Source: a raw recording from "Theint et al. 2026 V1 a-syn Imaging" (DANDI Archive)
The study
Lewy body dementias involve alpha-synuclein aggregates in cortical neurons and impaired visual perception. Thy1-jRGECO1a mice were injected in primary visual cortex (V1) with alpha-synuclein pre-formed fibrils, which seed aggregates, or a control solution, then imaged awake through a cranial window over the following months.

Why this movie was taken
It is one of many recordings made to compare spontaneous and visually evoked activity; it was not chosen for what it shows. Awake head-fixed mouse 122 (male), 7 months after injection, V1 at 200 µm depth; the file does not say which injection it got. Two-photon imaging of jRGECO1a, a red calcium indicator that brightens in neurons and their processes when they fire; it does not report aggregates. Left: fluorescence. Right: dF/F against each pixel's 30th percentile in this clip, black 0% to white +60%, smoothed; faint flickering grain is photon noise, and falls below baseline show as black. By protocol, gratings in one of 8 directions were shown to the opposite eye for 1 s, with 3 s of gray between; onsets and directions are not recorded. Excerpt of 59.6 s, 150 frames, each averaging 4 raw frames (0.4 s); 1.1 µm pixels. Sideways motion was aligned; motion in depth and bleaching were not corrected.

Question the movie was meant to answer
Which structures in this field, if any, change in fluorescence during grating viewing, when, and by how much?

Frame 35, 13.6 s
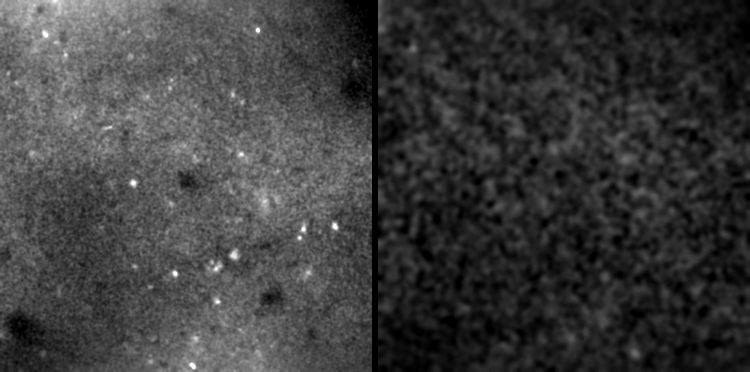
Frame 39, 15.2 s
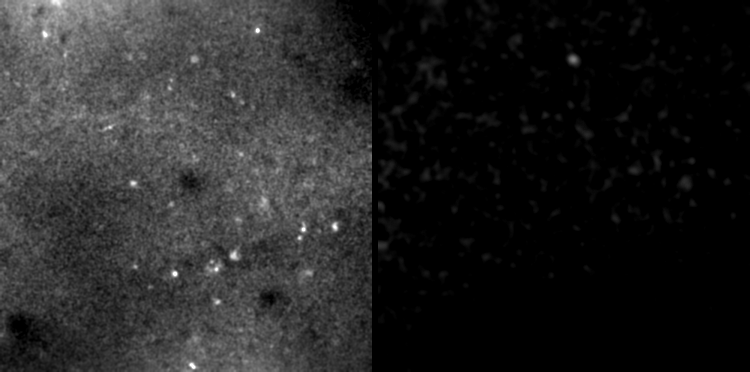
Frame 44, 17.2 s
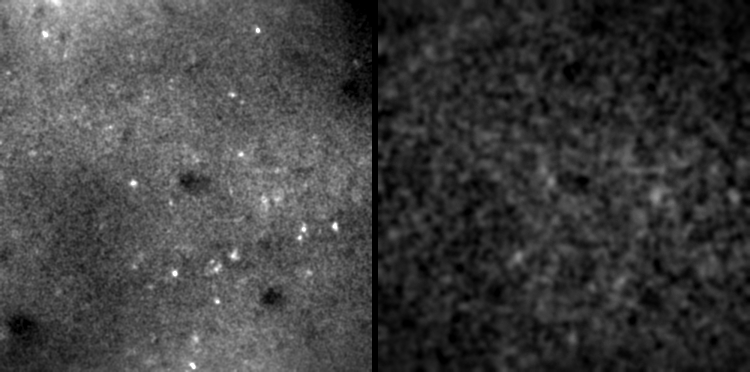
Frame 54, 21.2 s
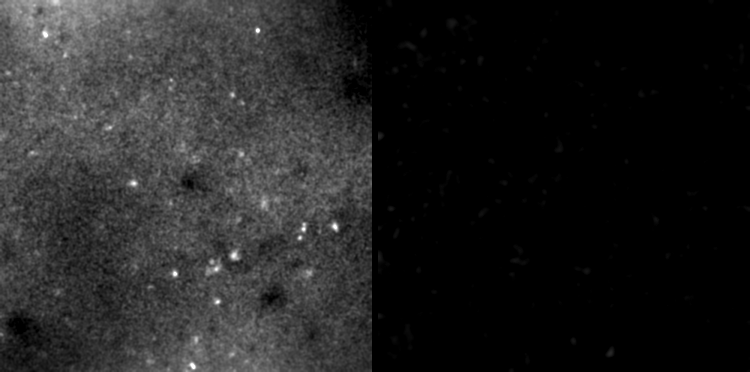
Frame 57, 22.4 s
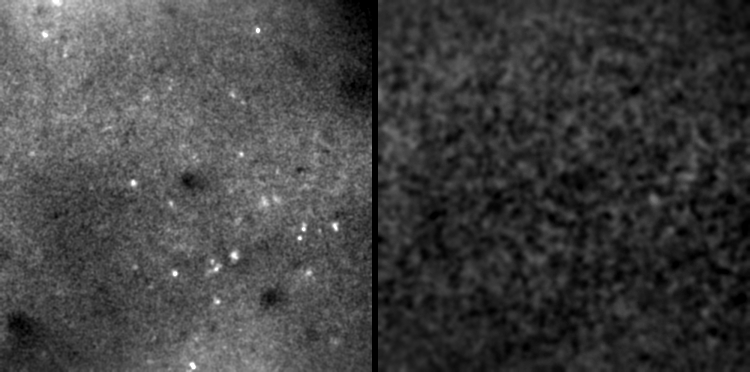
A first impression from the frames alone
The regional seesaw may be a band of elevated neuropil signal that sweeps slowly across V1. Seen: the gain is below the oblique edge at 16.8 s, in a middle belt at 17.2 s and toward the opposite upper side by 18.4 s. At 52.4 s the lower corner is high and by 54.4 s the opposite upper side is. At 35.6 and 56.0 s the remaining signal is mostly in a middle belt, with lower signal on both sides. The notes treat this as two regions taking turns, but the middle stage suggests progression. Inference: a lag of about 1 s across a field of roughly 270 µm implies a few tenths of a mm per second. Known: horizontal axons conduct far faster, and a 0.1 s raw frame is too short for raster timing to explain it. A neural wave carried by local axons is therefore unlikely. Better candidates are a moving visual input crossing the retinotopic map, a blood-volume front, or tilted tissue motion with a phase lag.

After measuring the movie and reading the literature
Two visual-cortex patches alternate; no slow sweep
In one mouse's visual cortex, two neighbouring patches of tissue brighten at different moments of the 4-second grating cycle (their difference kept its timing in 15 of 15 cycles), and the band that seemed to sweep slowly between them is best explained as the zone where the two signals mix.

The first reader saw elevated neuropil signal pass from lower right, through a middle belt, to upper left, and proposed a slow sweep across V1. The quoted frames show that order, but they hold the two strongest middle-high frames of 150; only three exceed 1%, three show the opposite, and 1 of 41 hand-overs passes through a middle excess.

What is seen is a regional rhythm. With the field mean removed, one spatial pattern holds 60% of the variance and half its power lies at the 4 s grating period. The difference between regions keeps its phase in 15 of 15 cycles (14 within 45 degrees), and the upper left lags in 12 of 15, by about 1 s in the cycle mean. The same mouse at 102 um shows a similar lower-right region, but not a reliable order. Three other mice show no clear split; a movie without gratings shows none, though at another depth and date.

Measurements against my reading come first. On fine tiles the raw wave-like fraction is 5.5%, close to that of a 1.1 s sweep; corrected for noise by split halves it is 2.2% (at most 3.4%), which excludes a 1.1 s sweep (5.9%) but not a 0.5 s one. At 102 um the test decides nothing. The border is broad, and 3 of 15 cycles are fitted less well.

Against a slow sweep: strip phasors lie on one line (0.4% off it); the middle is predicted from the two sides in held-out cycles (R2 0.946, 0.958); 0.6% of its residual is at 4 s, where inserted sweeps leave 9-28%; and its amplitude dips to 0.62 of the ends. Mixing two signals about 1 s apart gives a graded phase map and an occasional middle peak. Per-pixel baseline, alignment and raster timing cannot create two phases; averaging to 0.4 s could hide a fast sweep.

Cause is untested. Neuropil calcium is favoured: bright puncta change only 0.1-0.2 times as much as surrounding haze, where pure shading predicts 1. But only five puncta are usable at lower right, the slopes are not zero, and image similarity falls when the field brightens (-0.60), so depth motion probably adds to whole-field swings. Retinotopic position, or an areal border, is inference; onsets and maps are missing.

The source paper could not be opened. The nearest paper opened, PMC10942589, already shows that two sequential regions mimic travelling waves; what remains is a possible example in one mouse's V1 neuropil. The slow-sweep reading should be dropped; the timing difference deserves a check with stimulus times and a retinotopic map.

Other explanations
1. Slow travelling band (about 1 s across the field): against, the five measures above; for, the graded phase map (1.2-2.3 s), which mixing also gives. About 4%. A faster sweep (<=0.5 s) within the mixture: fine-tile test does not exclude it; strip residual and amplitude dip argue against. About 6%.
2. Moving visual input crossing the map: predicts the same sweep; a drifting grating fills its aperture and varied directions should not share one phase order. Untested because directions are not recorded. Within the figures above.
3. Depth or tilted tissue motion: lateral shift follows the cycle by <=0.07 px and correlates <=0.18 with the regional difference. Bright puncta change 0.23+-0.05 (upper left, n=36), 0.12+-0.10 (lower right, n=5) and 0.14+-0.04 (102 um, n=92) as much as surrounding haze; pure shading predicts 1. Against me: these slopes are above zero in two of three groups, and image similarity correlates -0.60 with upper-left brightness, so some motion or shading is likely in the whole-field swings. About 10% as cause of the regional pattern.
4. Blood-volume shading: same puncta test, thin at lower right (5 puncta, median -0.31+-0.85). About 8%.
5. Screen light: should add equally to bright and dark pixels; change scales with baseline in the upper left (75 at baseline 112 to 366 at 375), less cleanly at lower right (165 at 161 to 270 at 361). About 3%.
6. Border with a neighbouring visual area: not excluded, no map.
The decisive tests (second calcium-insensitive channel, stimulus times, retinotopic map) cannot be run here.

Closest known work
PMC10942589 (passages read): NEAREST. Two sequentially activated discrete regions with overlapping spread look like travelling waves, with graded phase maps and a moving peak. Same appearance. Differs: EEG simulation, analytic model and turtle cortex, not mouse neuropil calcium. Left as new: only a candidate instance of it in one mouse's V1 neuropil.
PMC5519560 (passages read): mouse V1 L2/3 neuropil follows large gratings reliably and is widely correlated, falling about 11% over 200 um. Same: grating-driven neuropil. Differs: our far strips correlate only 0.5-0.6; no two-phase domains in the passages read.
PMC7366664 (passages read): coherent-motion responses vary along V1 elevation; strength, not timing.
PMC7615062 (not opened, abstract): MEG 'travelling wave' explained by two sources.
PMC6181368 (not opened): Thy1-jRGECO1a mouse lines.

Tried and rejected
Raw 0.25 Hz phase map: graded, cannot by itself separate wave from mixture. Whole-trace lag: <=0.11 s but dominated by shared signal, so not used. Sharp-step fit: the border is broad; for 102 um it left a 0.2% region, so weight-based regions replaced it. Uncorrected fine-tile quadrature (5.5%) resembles a 1.1 s wave; split-half correction reduces it to 2.2%. 102 um standing test inconclusive. Processing: the display baseline is per pixel and linear, and all measures used the left panel, so it cannot make two phases; the alignment is rigid with 1 raw px largest shift. Averaging 4 raw frames blurs events under 0.4 s and could hide a fast sweep; the excerpt holds 15 whole 4 s cycles. Raster timing (0.1 s) is too short for a 1 s difference.

